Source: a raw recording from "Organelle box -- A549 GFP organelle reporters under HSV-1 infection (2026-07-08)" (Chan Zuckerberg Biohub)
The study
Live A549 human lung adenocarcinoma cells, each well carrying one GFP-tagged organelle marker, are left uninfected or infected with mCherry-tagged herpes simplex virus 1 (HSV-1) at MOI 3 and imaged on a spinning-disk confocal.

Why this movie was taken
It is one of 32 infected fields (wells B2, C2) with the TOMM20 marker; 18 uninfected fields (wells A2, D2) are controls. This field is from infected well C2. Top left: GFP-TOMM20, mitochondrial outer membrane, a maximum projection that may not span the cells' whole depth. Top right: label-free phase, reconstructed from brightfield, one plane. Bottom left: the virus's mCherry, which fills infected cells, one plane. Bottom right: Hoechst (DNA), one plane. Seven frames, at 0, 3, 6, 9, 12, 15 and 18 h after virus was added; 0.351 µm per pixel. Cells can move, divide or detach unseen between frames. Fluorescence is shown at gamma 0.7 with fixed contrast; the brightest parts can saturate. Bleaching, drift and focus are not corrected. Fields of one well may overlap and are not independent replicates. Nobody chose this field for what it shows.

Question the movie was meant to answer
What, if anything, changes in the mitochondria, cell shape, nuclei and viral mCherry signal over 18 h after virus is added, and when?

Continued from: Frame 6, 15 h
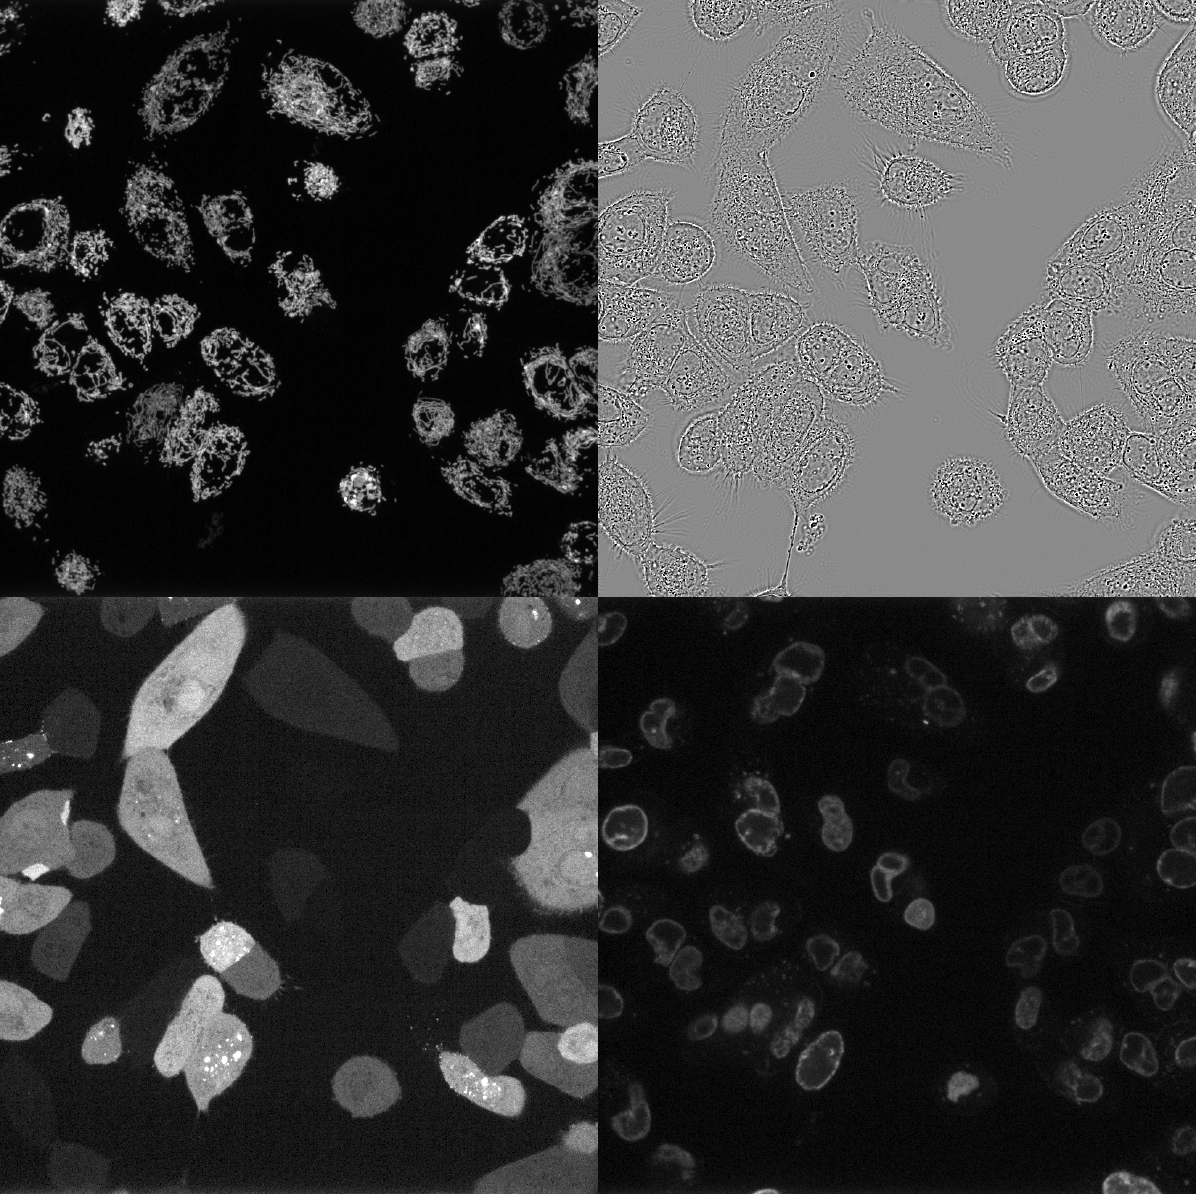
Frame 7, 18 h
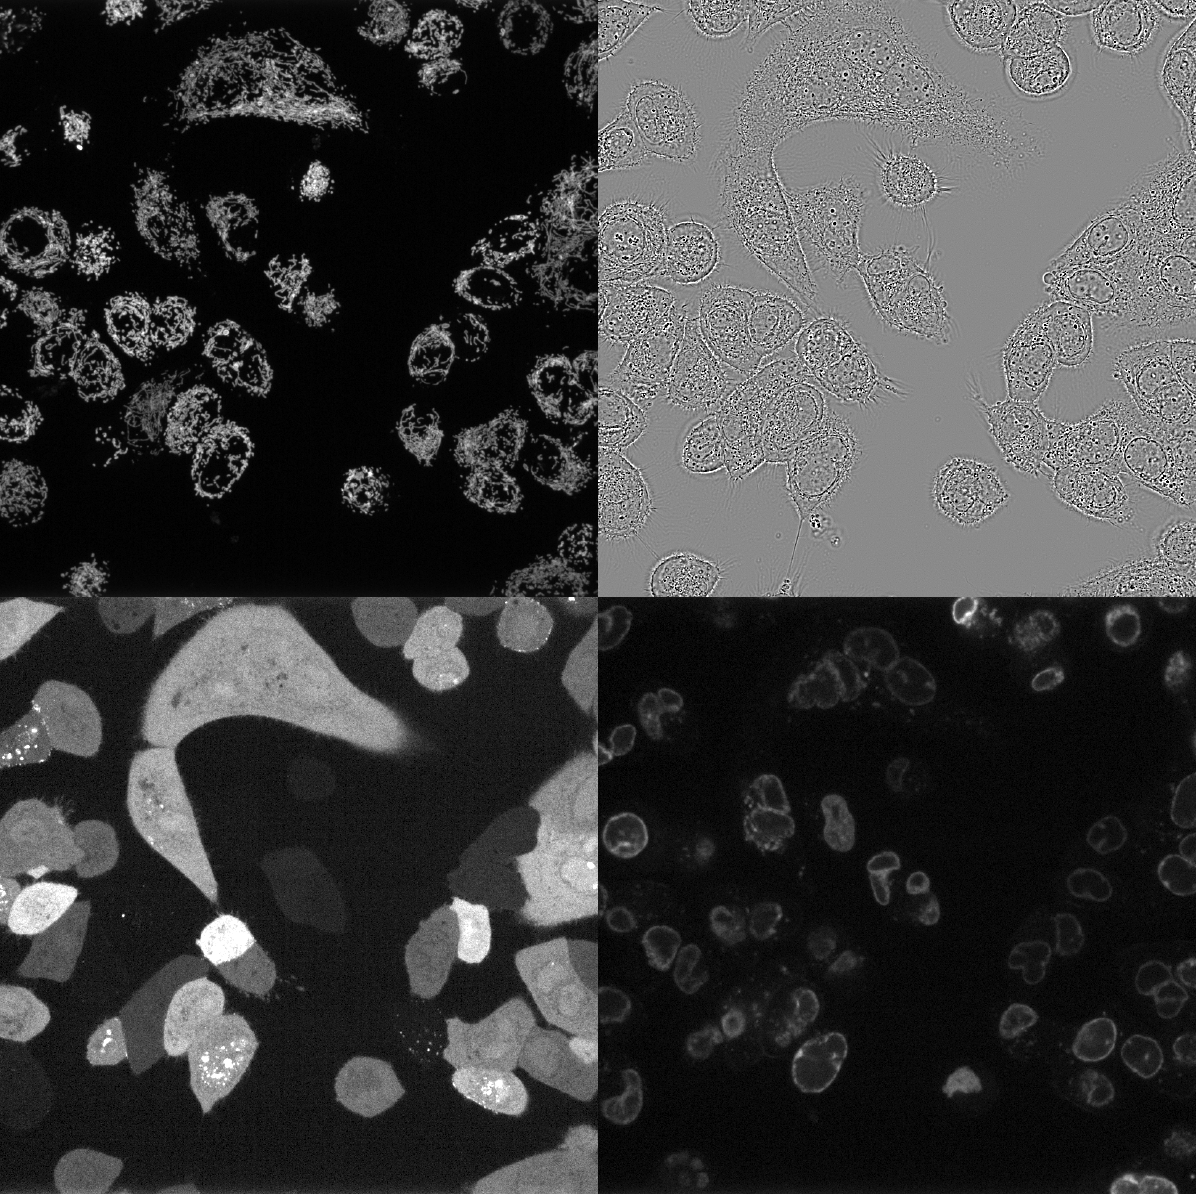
Infection appears to join cells again, on a larger scale. The strongly positive binucleate body and its much dimmer binucleate neighbour, separate at 15 h, have been replaced by one crescent-shaped body with nearly even mCherry, four nuclei and a continuous mitochondrial network. Membrane fusion and cytoplasmic mixing, probably driven by viral glycoproteins, best explain this. Mixing alone would have diluted the mCherry more than is seen, so viral protein probably kept accumulating as well. The event fell between frames, so overlap is not fully excluded, and even mCherry alone proves nothing: one touching pair that nearly matched at 15 h now differs again, and an adjoining rounded pair matches while keeping distinct outlines. Mitochondria in the joined body are mostly short rods, packed along its concave edge, perhaps following microtubules or edge tension.

Viral protein continues to accumulate in late starters. The cell bearing its neighbour's puncta still lacks clear mCherry of its own, but its nucleus has become hollow, consistent with spread of infection to it, though not proof.

Mitochondrial shortening is now widespread, with about 40% more free ends for their length than at 9 h. Uninfected fields show no such swing, so this is probably a late effect of infection. The faint cell on retraction fibres rounds further, its mitochondria tightly packed.

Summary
HSV-1 delivers its genome to the nucleus, where viral transcription and replication reorganise the host cell. At 0 h the A549 cells form flat islands with varied mitochondrial networks and no detectable mCherry. By 3 h they spread into the gap and many networks lengthen. By 6 h one cell makes clear mCherry and another is just detectable, while margins retract and mitochondria gather into perinuclear cages. At 9 h more than a dozen cells are positive, networks are at their longest, and many nuclei are hollow with Hoechst at the rim, consistent with replication compartments displacing chromatin, as in other HSV-1 infections [PMC6832731]. By 12 h two pairs of neighbours have apparently fused and mitochondria begin to break up. At 15 h mCherry reaches most cells, puncta multiply and the shortening is strongest in positive cells. By 18 h one fused body has apparently joined a further neighbour, giving four nuclei in one cytoplasm, and short mitochondria are widespread.

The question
Viral mCherry is absent at 0 and 3 h, first seen at 6 h, widespread at 9 h and in most cells by 15 h. Rimmed nuclei are suggestive at 6 h, about 40% of those measured at 9-12 h and about two thirds at 15-18 h, with no such rise in three uninfected fields. Cells cover about 80% of the field at 3 h, 65% at 9 h and 61% from 12 h on, whereas uninfected sheets rise from 59-80% to 93-97%; the retraction is therefore probably an effect of infection. Mitochondria change in two phases: they lengthen and draw around nuclei from 3 to 9 h, mostly before mCherry is visible, then shorten from 12 to 18 h, mainly in mCherry-positive cells. Two other infected fields follow this course, with somewhat different timing; uninfected networks show no such swing. These comparisons rest on two infected and two uninfected wells, and the movie does not show the mechanism.

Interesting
Fusion begins by 12 h and recurs by 18 h: neighbours with very different mCherry become one evenly labelled, multinucleate body. Viral glycoprotein-driven fusion is likely; I am fairly confident, though no merging was seen directly. Minute-scale imaging with a membrane dye, mixed cytoplasmic labels, or a fusion-blocking antibody would test it.

Some nuclei become hollow before their cells show mCherry, and one that rims at 12 h sits in a cell still without its own mCherry at 18 h. Replication may begin before this reporter is detectable, so "negative" cells may be infected. I am moderately confident, since focus can mimic hollowness. Confocal stacks with ICP4 or ICP8 staining would test it.

A subset of cells forms mCherry puncta over rimmed nuclei from 9 h. By 15-18 h some lie over an adjoining cell without its own mCherry, whose nucleus then hollows. They could be released virus reaching a neighbour, or aggregates and debris. I am confident of the puncta and their place, not their identity. Identifying the tagged protein, capsid staining and correlative electron microscopy would distinguish these.

